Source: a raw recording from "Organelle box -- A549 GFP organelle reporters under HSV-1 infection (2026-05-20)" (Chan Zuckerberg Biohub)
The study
Live A549 human lung adenocarcinoma cells, each well carrying one GFP-tagged organelle marker, were left uninfected or infected with mCherry-tagged herpes simplex virus 1 at MOI 3 and filmed on a spinning-disk confocal. The collection lets organelles be compared with and without infection.

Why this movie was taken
It is one of 9 uninfected control fields with this marker, against 16 infected fields in well B4; nobody chose it for what it shows. No virus was added here. Four panels show one field. Top left: GFP-VPS35, a marker for retromer / endosomes, as the archive's maximum projection, which may not span the cells' whole depth. Top right: label-free phase, one plane. Bottom left: the viral mCherry channel, one plane. Bottom right: Hoechst (DNA), one plane. There are 8 frames, at 0, 3, 6, 9, 12, 15, 18 and 21 h after virus was added to the infected wells; cells can move, divide or detach unseen between frames. Scale 0.349 µm per pixel. Fluorescence is reduced in size, with fixed contrast and gamma 0.7; the brightest parts can saturate. Bleaching, drift and focus are uncorrected. Fields of one well may overlap and are not independent replicates.

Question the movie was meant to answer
Without infection, do the VPS35 signal, the cells and their nuclei change over 21 h, and if so how?

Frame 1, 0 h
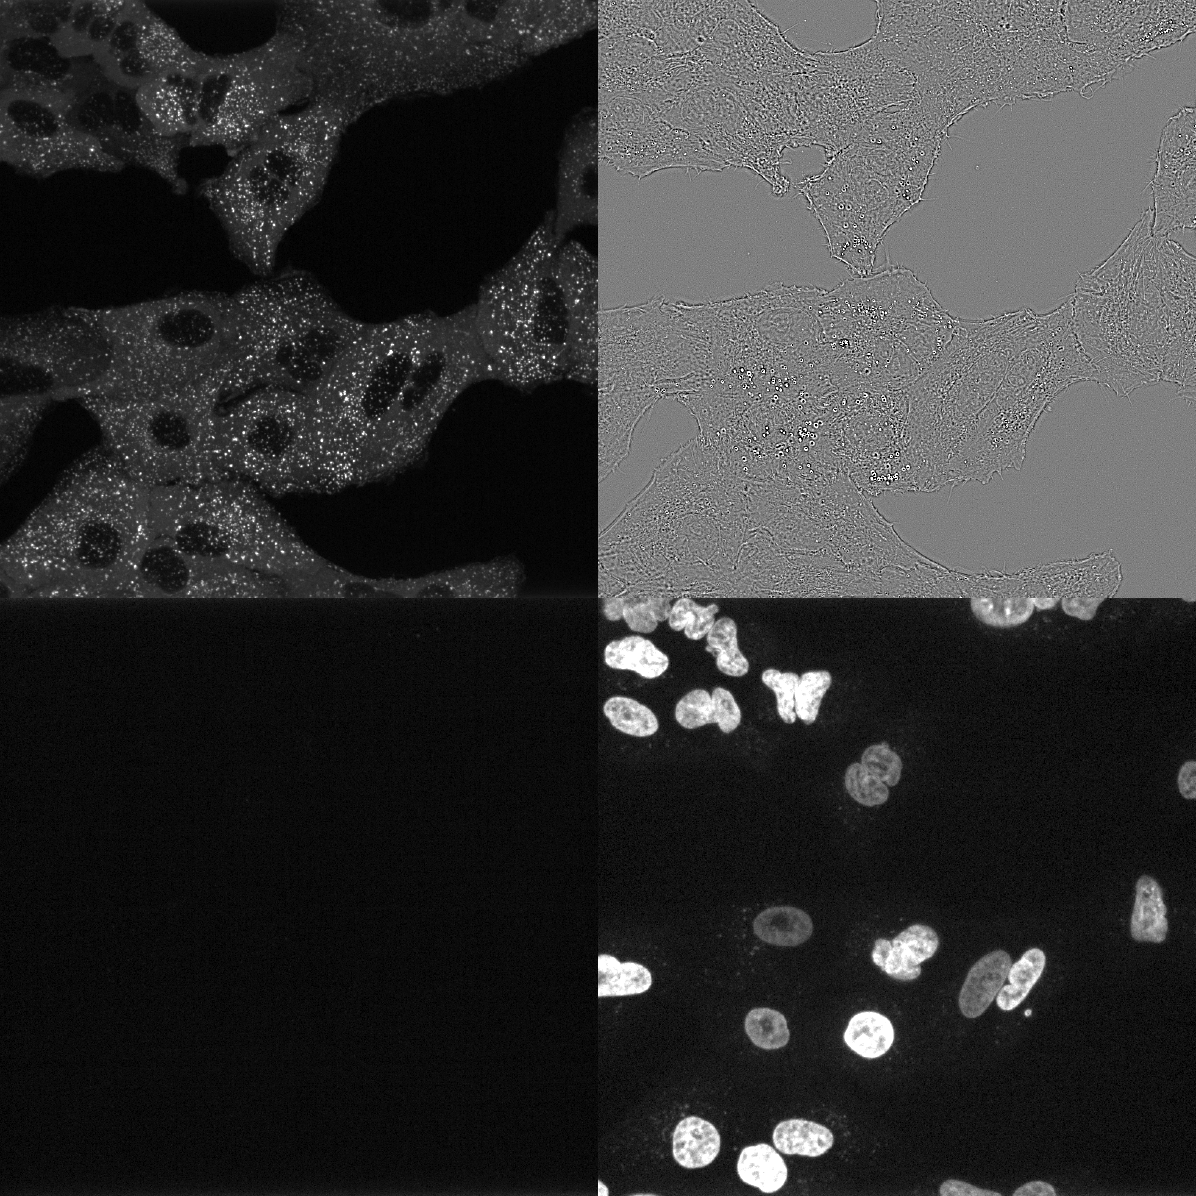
These uninfected A549 cells are sorting endocytosed membrane proteins through endosomes, and GFP-VPS35 marks the machinery. VPS35 is the scaffold of retromer, with VPS26 and VPS29. Other work shows that Rab7 and a sorting nexin, SNX3, recruit this complex to endosomes (PMC6031384), where it helps pack cargo into tubules bound for the Golgi or plasma membrane, sparing it from lysosomal degradation. The bright puncta are therefore probably retromer-coated endosomes, and the dim haze around them the cytosolic pool. Nuclei exclude the haze; puncta seen over them probably lie above or below, since this is a projection. The series asks whether this distribution, and the cells themselves, hold steady for 21 h without virus, giving a baseline for infected wells.

At the start the cells are flat and attached, joined into strands and islands with free edges facing open substrate, which takes up a little over a third of the field. Puncta are scattered through the cytoplasm rather than gathered at one pole, but their brightness and density differ between neighbours, perhaps from unequal expression or cell thickness. No metaphase or anaphase figure is present, although two round nuclei stain so intensely that G2 DNA content or early chromatin condensation is possible. Several others are lobed or tightly paired, suggesting irregular or binucleate cells, and one has a small DNA body beside it, possibly a micronucleus. Refractile granules, perhaps lipid droplets or vacuoles, cluster in some central cells. The viral channel shows no mCherry signal, as expected.

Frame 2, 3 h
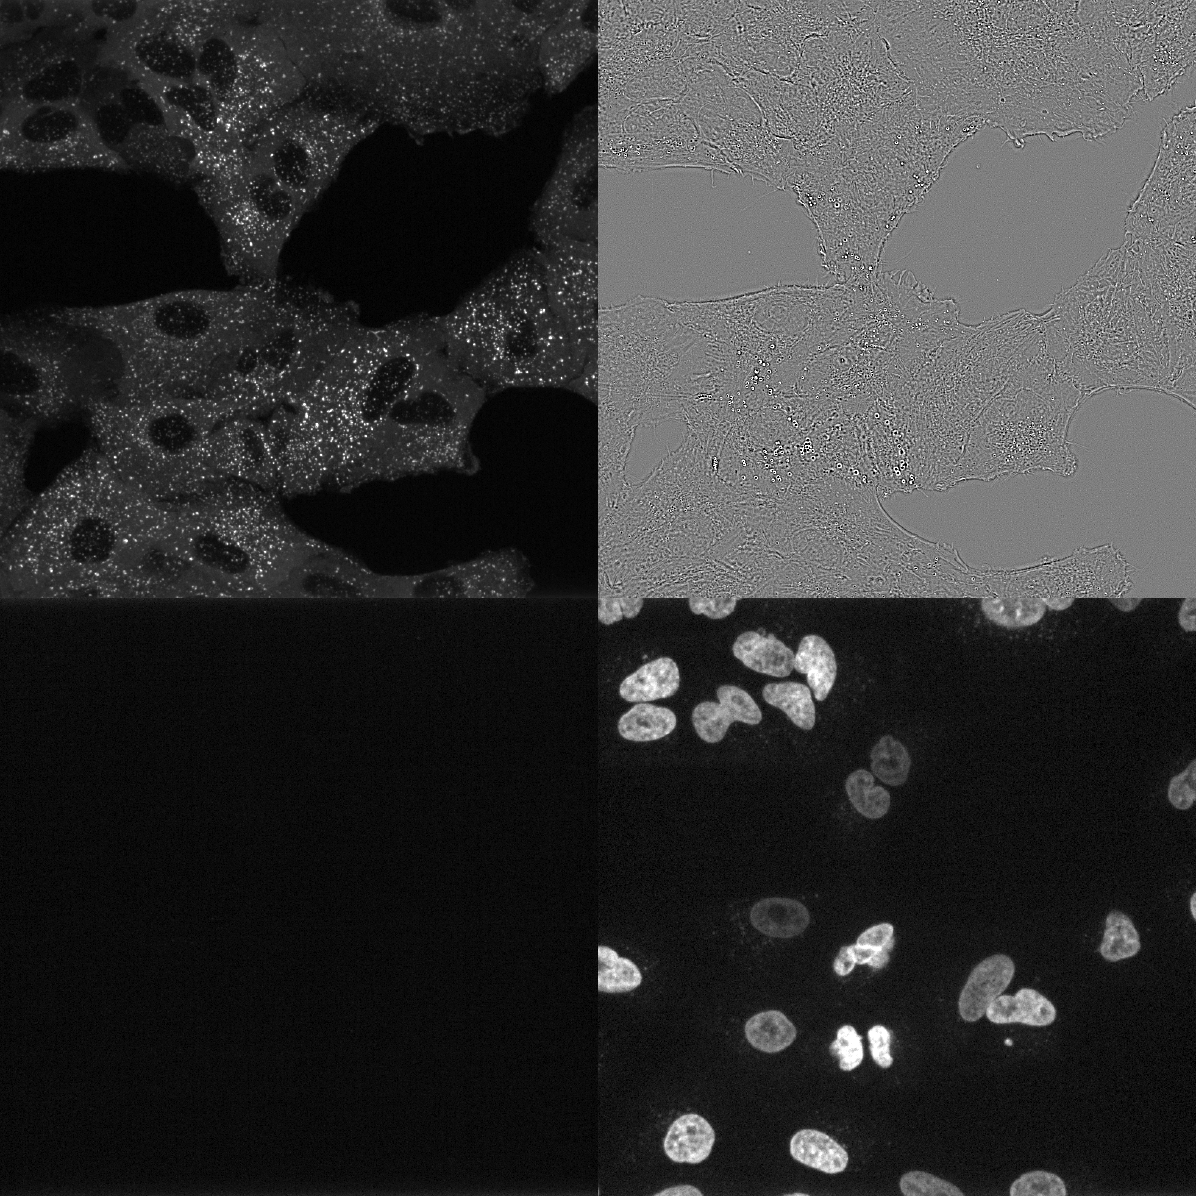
The uninfected culture is still proliferating and spreading. In the central island, one round, Hoechst-bright nucleus has been replaced by two small, compact, facing nuclei, each about half its area. These are probably sister nuclei re-forming after a division that fell between frames, and the intense Hoechst fits chromatin that has not fully decondensed. VPS35 puncta surround them, so retromer-bearing endosomes appear to have been shared out. The other intensely stained round nucleus, near the lower edge, has left the Hoechst plane; only a fuzzy VPS35-poor patch remains, so it may have divided or shifted under neighbours.

Elsewhere, cells have closed two gaps in the upper sheet and pushed a ruffled edge into open substrate, probably by actin-driven lamellipodia. Other margins are smooth and concave, suggesting tension along the free edge. The lobed DNA in the tapering upper region now resolves into two nuclei about 15 µm apart. No cell border is visible between them, so one binucleate cell and two tightly apposed cells both remain possible; the possible micronucleus persists.

VPS35 remains punctate and scattered, without widespread clustering or dispersal. Hoechst is weaker in most interphase nuclei, including ones that have not divided, so bleaching or dye loss is likelier than less DNA. No mCherry signal appears.

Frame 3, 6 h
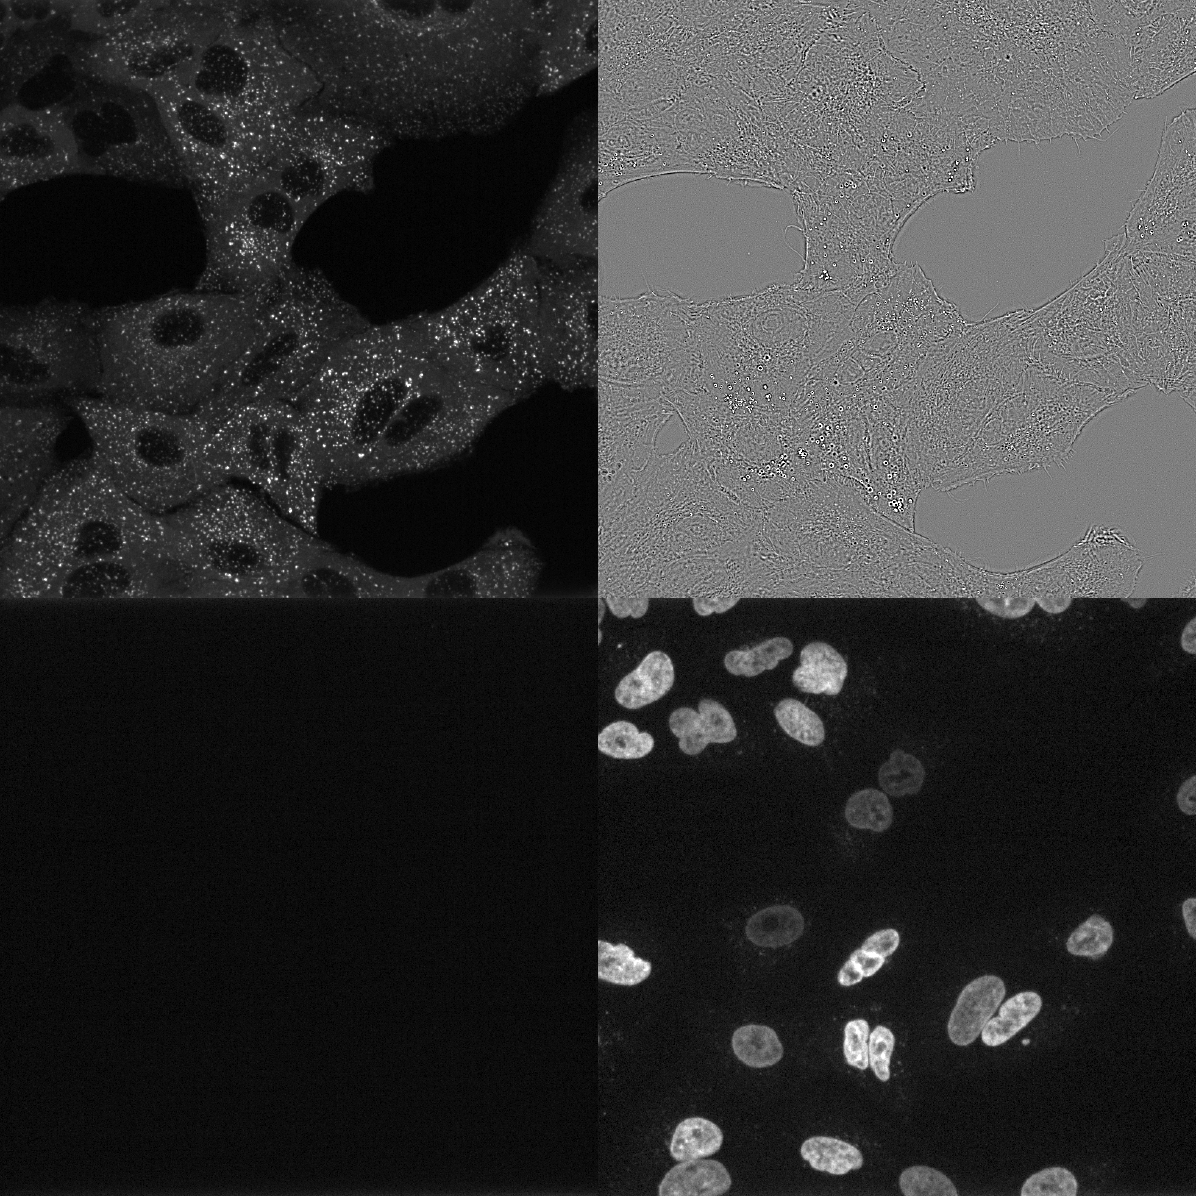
The newly divided cell is completing its return to interphase. Its two sister nuclei have enlarged and elongated, and their Hoechst signal, near-uniformly bright at 3 h, now resolves into chromatin texture with dark patches, probably nucleoli re-forming. This supports the division reading. The sisters have also drawn close together, so it remains unclear whether cytokinesis finished or left one binucleate cell.

Other nuclei are changing shape without dividing: the bent nucleus beside the possible micronucleus has straightened alongside its neighbour, while an upper one now looks three-lobed. Forces from the cytoskeleton in moving cells are a likely cause, though rotation could contribute.

Migration continues. The bridge between upper and central cells has broadened, the small left gap has shrunk, and a foot-like protrusion on the central island has given way to a smooth edge. Fine filaments along the upper margin are probably retraction fibres or filopodia. VPS35 puncta stay scattered through these rearrangements, so retromer distribution shows no clear shift. There is still no mCherry.

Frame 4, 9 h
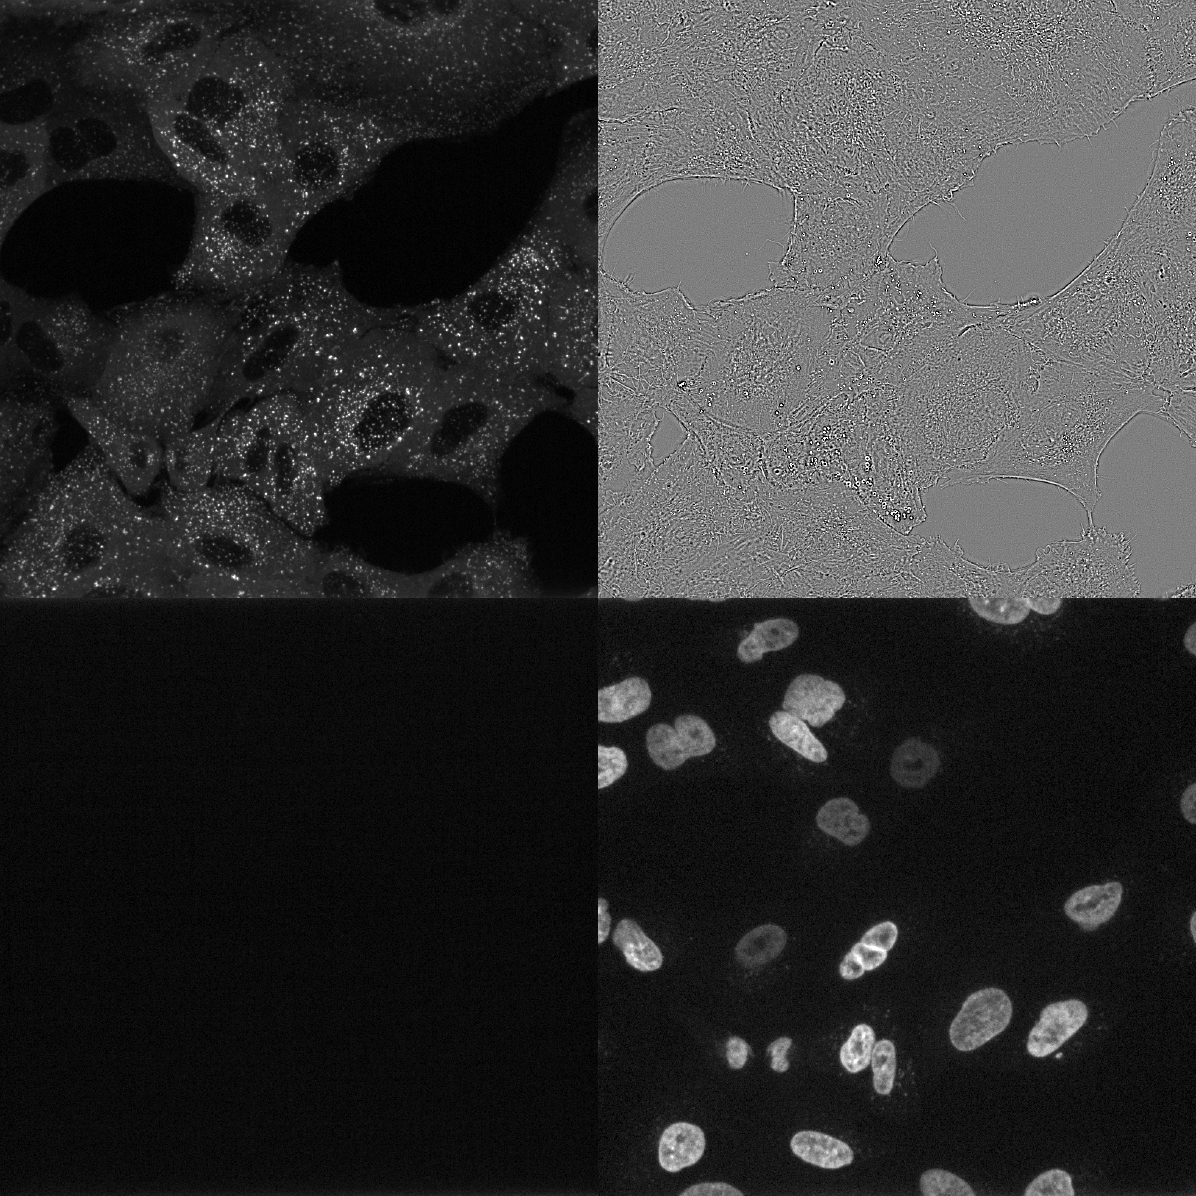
A second uninfected cell has divided. The oval interphase nucleus in the lower left of the central island has given way to two small, compact nuclei set about 15 µm apart, each a little under half its area and probably sisters re-forming at mitotic exit. VPS35 outlines a cleft between them, suggesting that cytokinesis is advanced, although any intercellular bridge cannot be resolved. Puncta lie in the surrounding cytoplasm, but their sharing is hard to judge. The earlier sisters remain adjacent interphase nuclei.

The two nuclei of the tapering upper region have moved from about 17 to 32 µm apart since 6 h, each now with its own puncta. This favours two separating cells over one binucleate cell, although no border is resolved. The nucleus carrying the possible micronucleus has also moved away from its neighbour, keeping the small body beside it, which fits a body within the same cell. The three-lobed upper nucleus now looks two-lobed, so its outline is changeable or depends on orientation.

Cells have also bridged the lower-right gap, splitting it in two, probably as protrusions met and adhered. VPS35 stays punctate, though one central-left cell looks finer and hazier, its nucleus less clearly excluded; thickness, overlap or focus could explain this better than retromer loss. There is still no mCherry.

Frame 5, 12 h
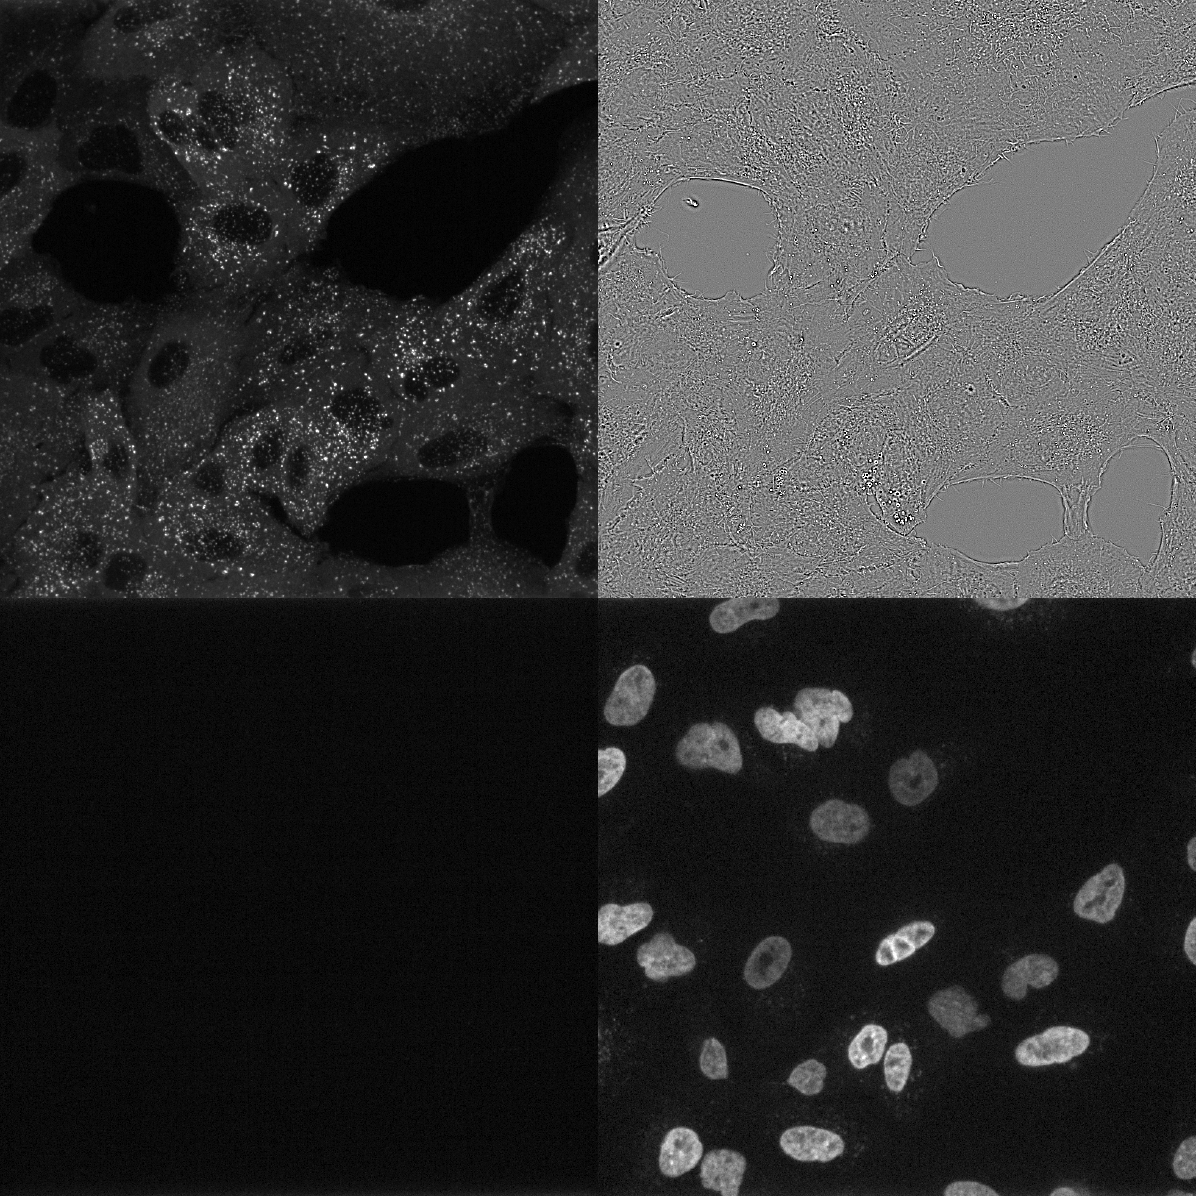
The uninfected cells keep proliferating. The sisters first seen at 9 h have grown and moved about 34 µm apart, and their less intense Hoechst fits decondensing chromatin. One tapers toward the other and trails a faint Hoechst-positive strand some 6 µm long from its tip, which could be the remnant of a chromatin bridge. In the central island, a large oval nucleus has given way to two dimmer, irregular nuclei, one with a small bud. This is probably a third division missed between frames: together the two carry roughly the parent's Hoechst signal, split about evenly. The bud could reflect a segregation error, and a nucleus moving in cannot be fully excluded.

The hazy central-left cell now excludes VPS35 clearly from its nucleus, supporting thickness or focus over retromer loss. The possible micronucleus is no longer distinct, perhaps out of plane. Several upper nuclei are more folded, while the compartmented central nucleus is unchanged.

Migrating cells have sealed the small left gap, narrowed the large left one by about a third and broadened the lower-right bridge. VPS35 puncta remain scattered, including around the new nuclei, without mCherry.

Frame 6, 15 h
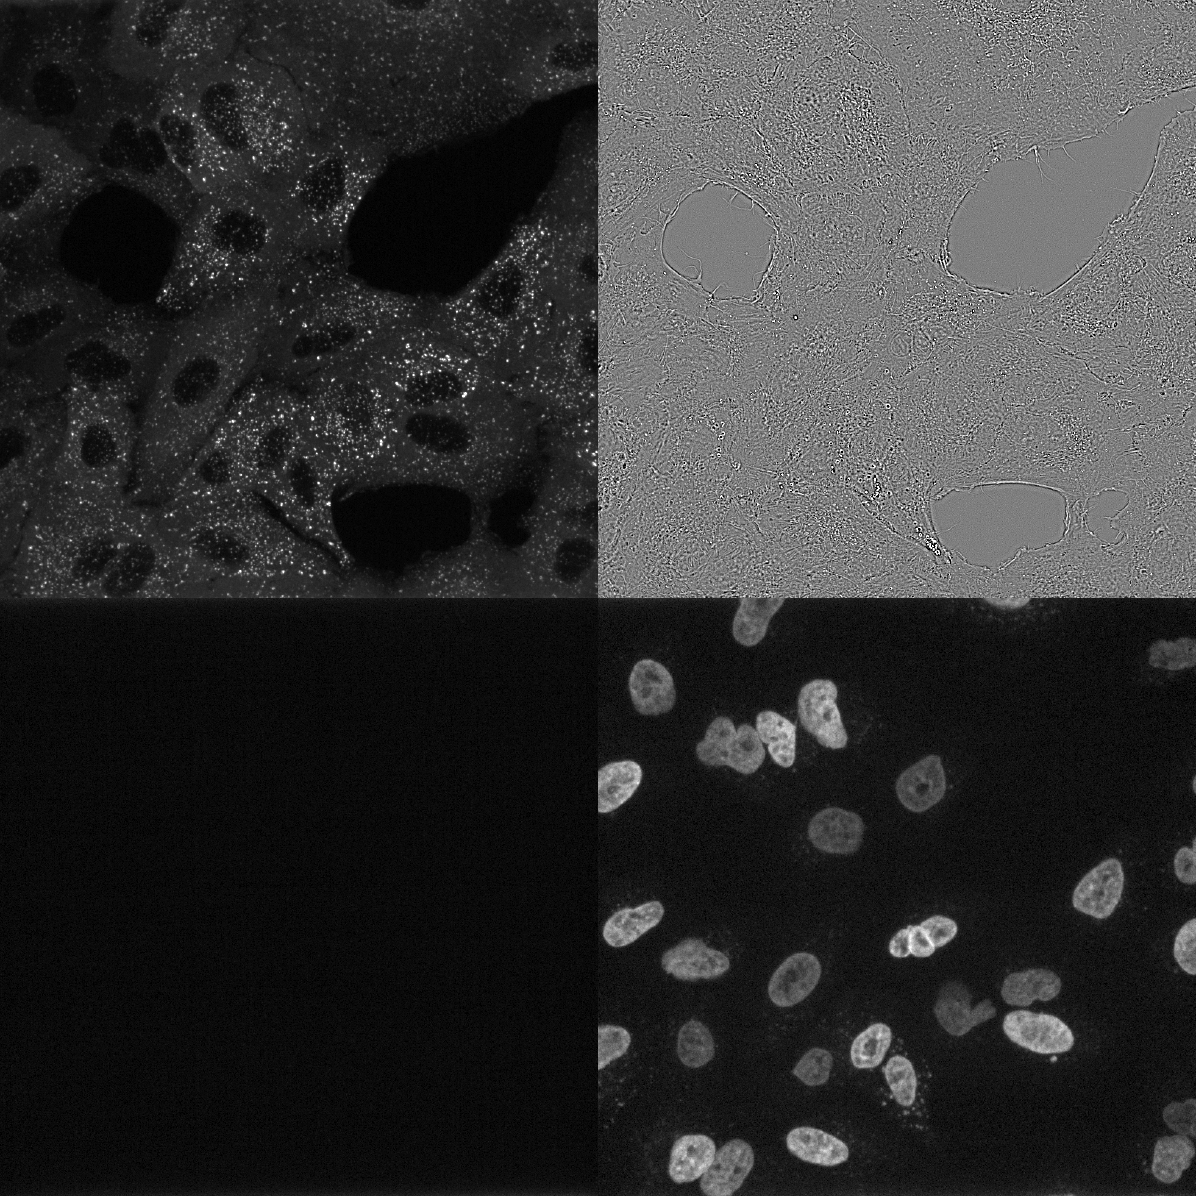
The uninfected cells keep closing the sheet, mostly by spreading. Cells around the smaller lower-right gap have covered about three-quarters of it since 12 h, leaving an irregular pocket lined by thin edges, probably lamellipodia about to meet. The two upper gaps have narrowed more modestly, by about 15% and 27%. Sealing is not uniform, because a slit between cells beside the remaining lower gap has lengthened, perhaps where tension pulls neighbours apart.

No new compact sister pair appears. The sisters from 9 h have moved further apart and rounded, and the faint strand at the tip of one is no longer visible, so any chromatin bridge has probably broken, retracted or left the plane. The hazy central-left cell's dim nucleus has about twice its 6 h Hoechst signal, whereas undivided neighbours have faded, as DNA replication would produce; focus could contribute. The proposed third division's two nuclei stay dim and irregular, and the bud on one has lengthened into an arm. The compartmented nucleus is more clearly segmented, and an upper tight pair has separated, so nuclear remodelling continues without viral mCherry.

VPS35 puncta around the first sister pair are slightly sparser but typically as bright as before, and retromer stays punctate and scattered across the field.

